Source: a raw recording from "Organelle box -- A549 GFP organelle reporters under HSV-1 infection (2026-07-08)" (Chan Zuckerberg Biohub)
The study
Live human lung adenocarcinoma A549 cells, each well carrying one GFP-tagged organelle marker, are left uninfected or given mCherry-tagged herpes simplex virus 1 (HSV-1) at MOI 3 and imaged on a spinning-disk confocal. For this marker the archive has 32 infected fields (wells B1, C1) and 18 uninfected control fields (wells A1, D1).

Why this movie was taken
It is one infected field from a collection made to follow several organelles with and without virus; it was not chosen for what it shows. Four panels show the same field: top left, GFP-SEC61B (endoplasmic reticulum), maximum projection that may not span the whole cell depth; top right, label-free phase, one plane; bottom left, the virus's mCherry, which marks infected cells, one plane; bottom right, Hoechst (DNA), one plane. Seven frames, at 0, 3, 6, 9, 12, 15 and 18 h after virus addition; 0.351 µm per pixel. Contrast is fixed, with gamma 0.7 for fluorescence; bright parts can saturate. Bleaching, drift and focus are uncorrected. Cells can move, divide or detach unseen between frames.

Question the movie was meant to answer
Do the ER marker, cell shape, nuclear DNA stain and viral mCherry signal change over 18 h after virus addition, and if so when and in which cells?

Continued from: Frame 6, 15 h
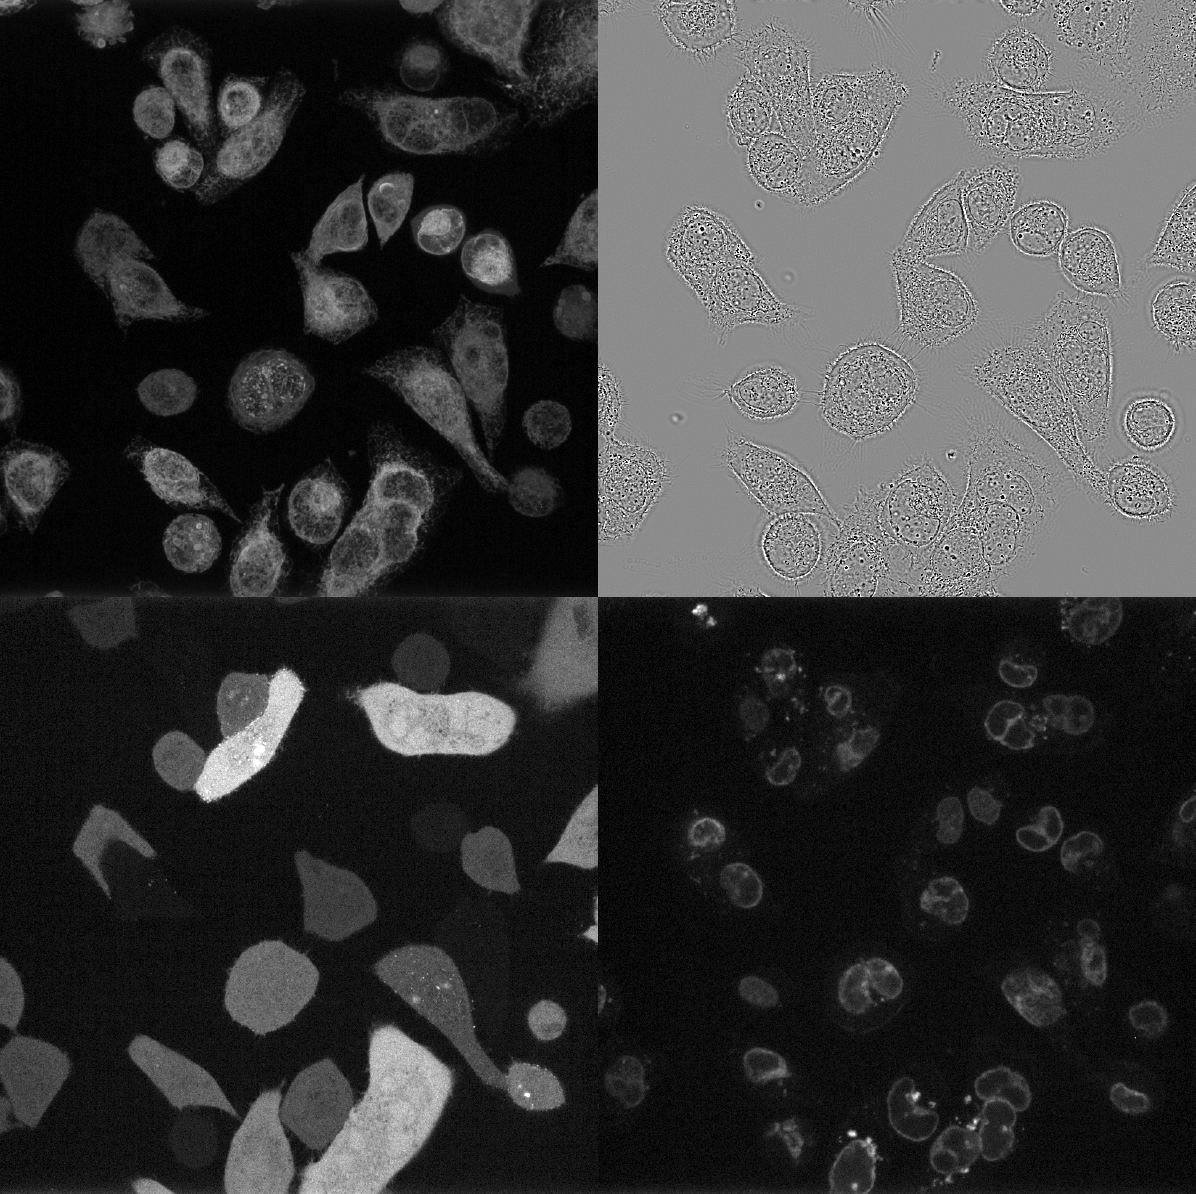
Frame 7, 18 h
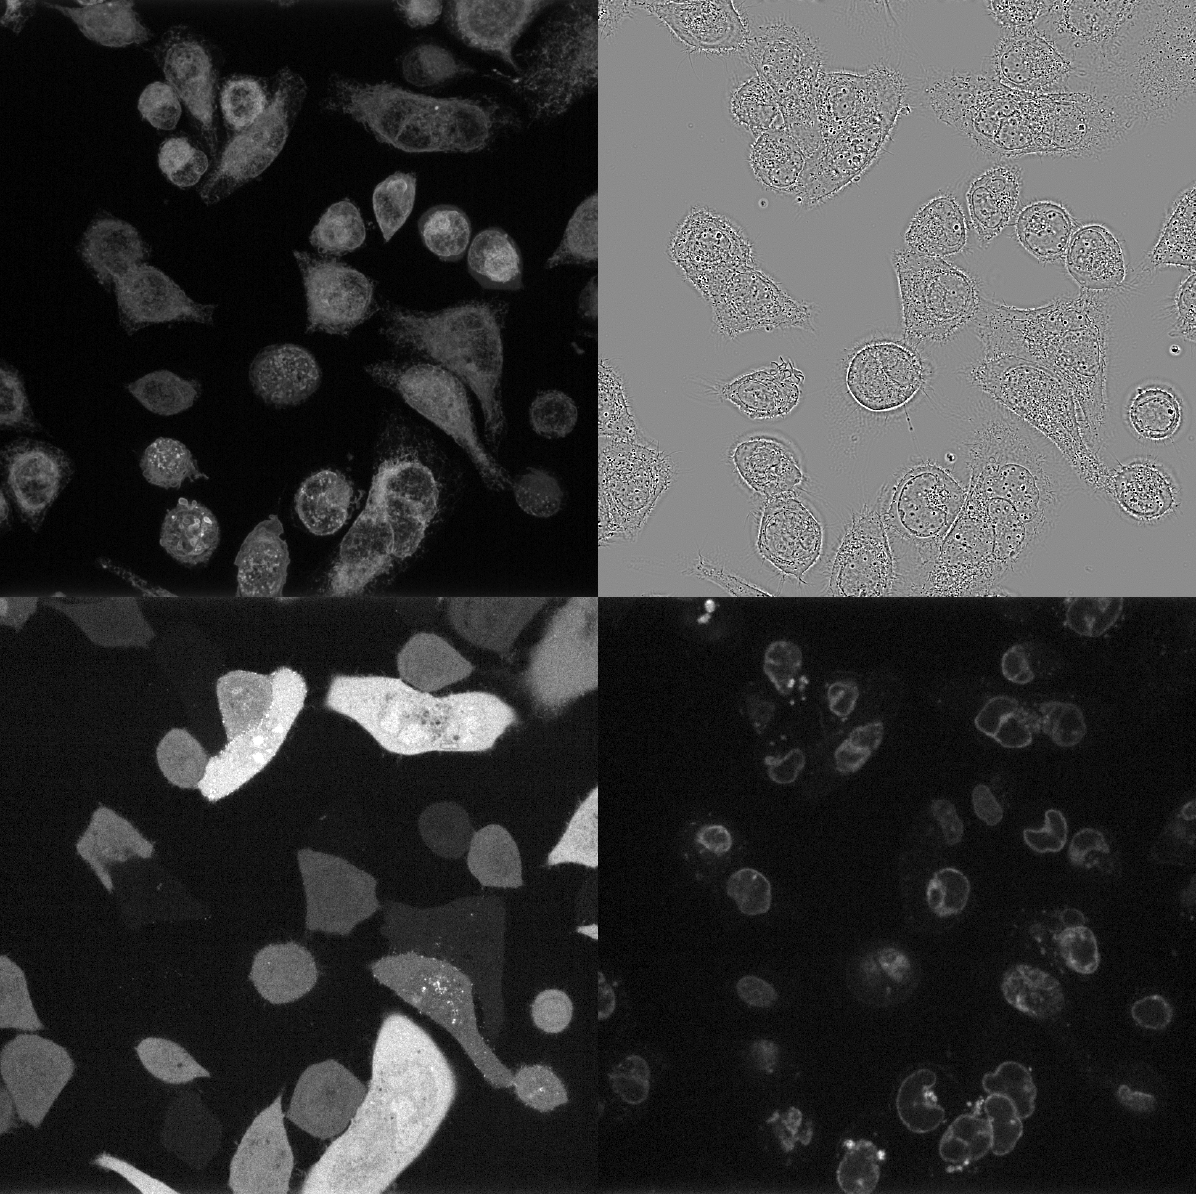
The infection is now late and nearly field-wide, but its stages remain staggered. The wide cell behind the elongated one, only faintly positive at 15 h, is now clearly so, and the cell above the upper fused mass has brightened sharply. The dark, vesicle-like holes between that mass's nuclei have become more distinct. In the elongated cell in the lower centre, mCherry puncta have clustered; they could be assembly sites, endosomes or aggregates.

SEC61B has become punctate or clumped in several lower cells, including the one whose compact patch sat in a nuclear hollow. One is tapered rather than round, and another has only faint mCherry that has not risen since 12 h, so neither crowding from rounding nor reporter level fully explains it. Spread cells in uninfected fields keep a lacy ER, so the change probably follows infection. The binucleate cell has shrunk further, to about 390 µm² in projection, but keeps mCherry, arguing against gross membrane rupture.

Hoechst rims persist in about half the nuclei in focus, consistent with chromatin displacement. A few cells remain dark: one of two upper-central neighbours, a small spindle at the left and perhaps a rounded cell at the upper left. The other upper-central neighbour has contracted with at most a trace of mCherry, so shape still does not report infection. At the left, the sharp mCherry boundary persists, further evidence against fusion there.

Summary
HSV-1 delivers its genome to the nucleus, then uses host transcription, translation and ER to make new virus. At 0–3 h mCherry is undetectable while A549 cells move and divide. At 6 h cells widely contract as the first traces of mCherry appear in two rounded cells. By 9 h about ten cells clearly express it at very different levels; by 12 h about twenty do, by 15 h most, and by 18 h nearly all. The staggered start probably reflects differences in dose, entry or cell state, with possible later spread.

Nuclei change as expression builds: isolated chromatin rings at 9 h become common hollow profiles by 15–18 h, consistent with replication compartments displacing host DNA. SEC61B stays lacy at first, gathers into a patch beside the nucleus in one cell at 9 h and in several by 12 h, and becomes punctate or clumped in some cells by 15–18 h. Some neighbours form apparently fused multinucleate masses. Most tracked cells remain attached at 18 h, without widespread lysis.

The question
Largely answered at 3 h resolution. mCherry: none at 0–3 h, a trace in two cells at 6 h, clear positives at 9 h, then increasing numbers and levels through 18 h. ER patches begin at 9 h and spread by 12 h, some before detectable mCherry; dots or clumps appear at 15–18 h in a subset including the binucleate and several lower cells. Hoechst rims are isolated at 9–12 h and present in about half the nuclei in focus at 15–18 h, mostly in positives. Contraction begins in one cell at 3 h and widely at 6 h; some cells re-spread, but cell-covered area falls from about 49% of the field to 30%, partly perhaps because the ER marker dims.

Three uninfected fields make virus the likely cause: their cells keep dividing and cover more area (to about 81%), their spread cells keep lacy ER, and rims are rare. Two other infected fields also contract, round up and form rims. Hoechst dims in controls too, so bleaching or dye loss contributes, but the larger early fall in infected fields probably adds rounding and focus loss. Within the infected field, shape tracks mCherry poorly from cell to cell.

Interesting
1. The two small cells beside the round pair, probably sisters born between 3 and 6 h, are among the last to express: one is dark at 18 h and the other has at most a trace, with small oval nuclei lacking obvious hollowing. Their mother may have escaped infection, or they inherited a restrictive state. Low expression is clear; kinship is probable and the cause unknown. Track lineages with frequent imaging and stain for ICP4 and viral genomes.

2. The two multinucleate masses become among the brightest mCherry objects. Fusion could pool viral genomes, or strong expression could promote fusion. Fusion is fairly likely, although it is described as rare in HSV-1 infections (PMC5962101); causality is unknown. The other brightest cell shows two nuclear profiles from 9 h, so it cannot serve as an unfused comparison. Mix differently labelled cells and compare gB-null virus or block fusion after entry.

3. SEC61B patches sit in nuclear hollows, sometimes before mCherry. Two of these nuclei were already notched at 0 h, so the hollow came before the patch. Patches could mark early ER remodelling or membranes crowded around the centrosome or Golgi. The association is moderately certain, its cause low. Co-image Golgi, centrosome and lamin in z-stacks, alongside mock infection and a viral DNA-synthesis inhibitor.

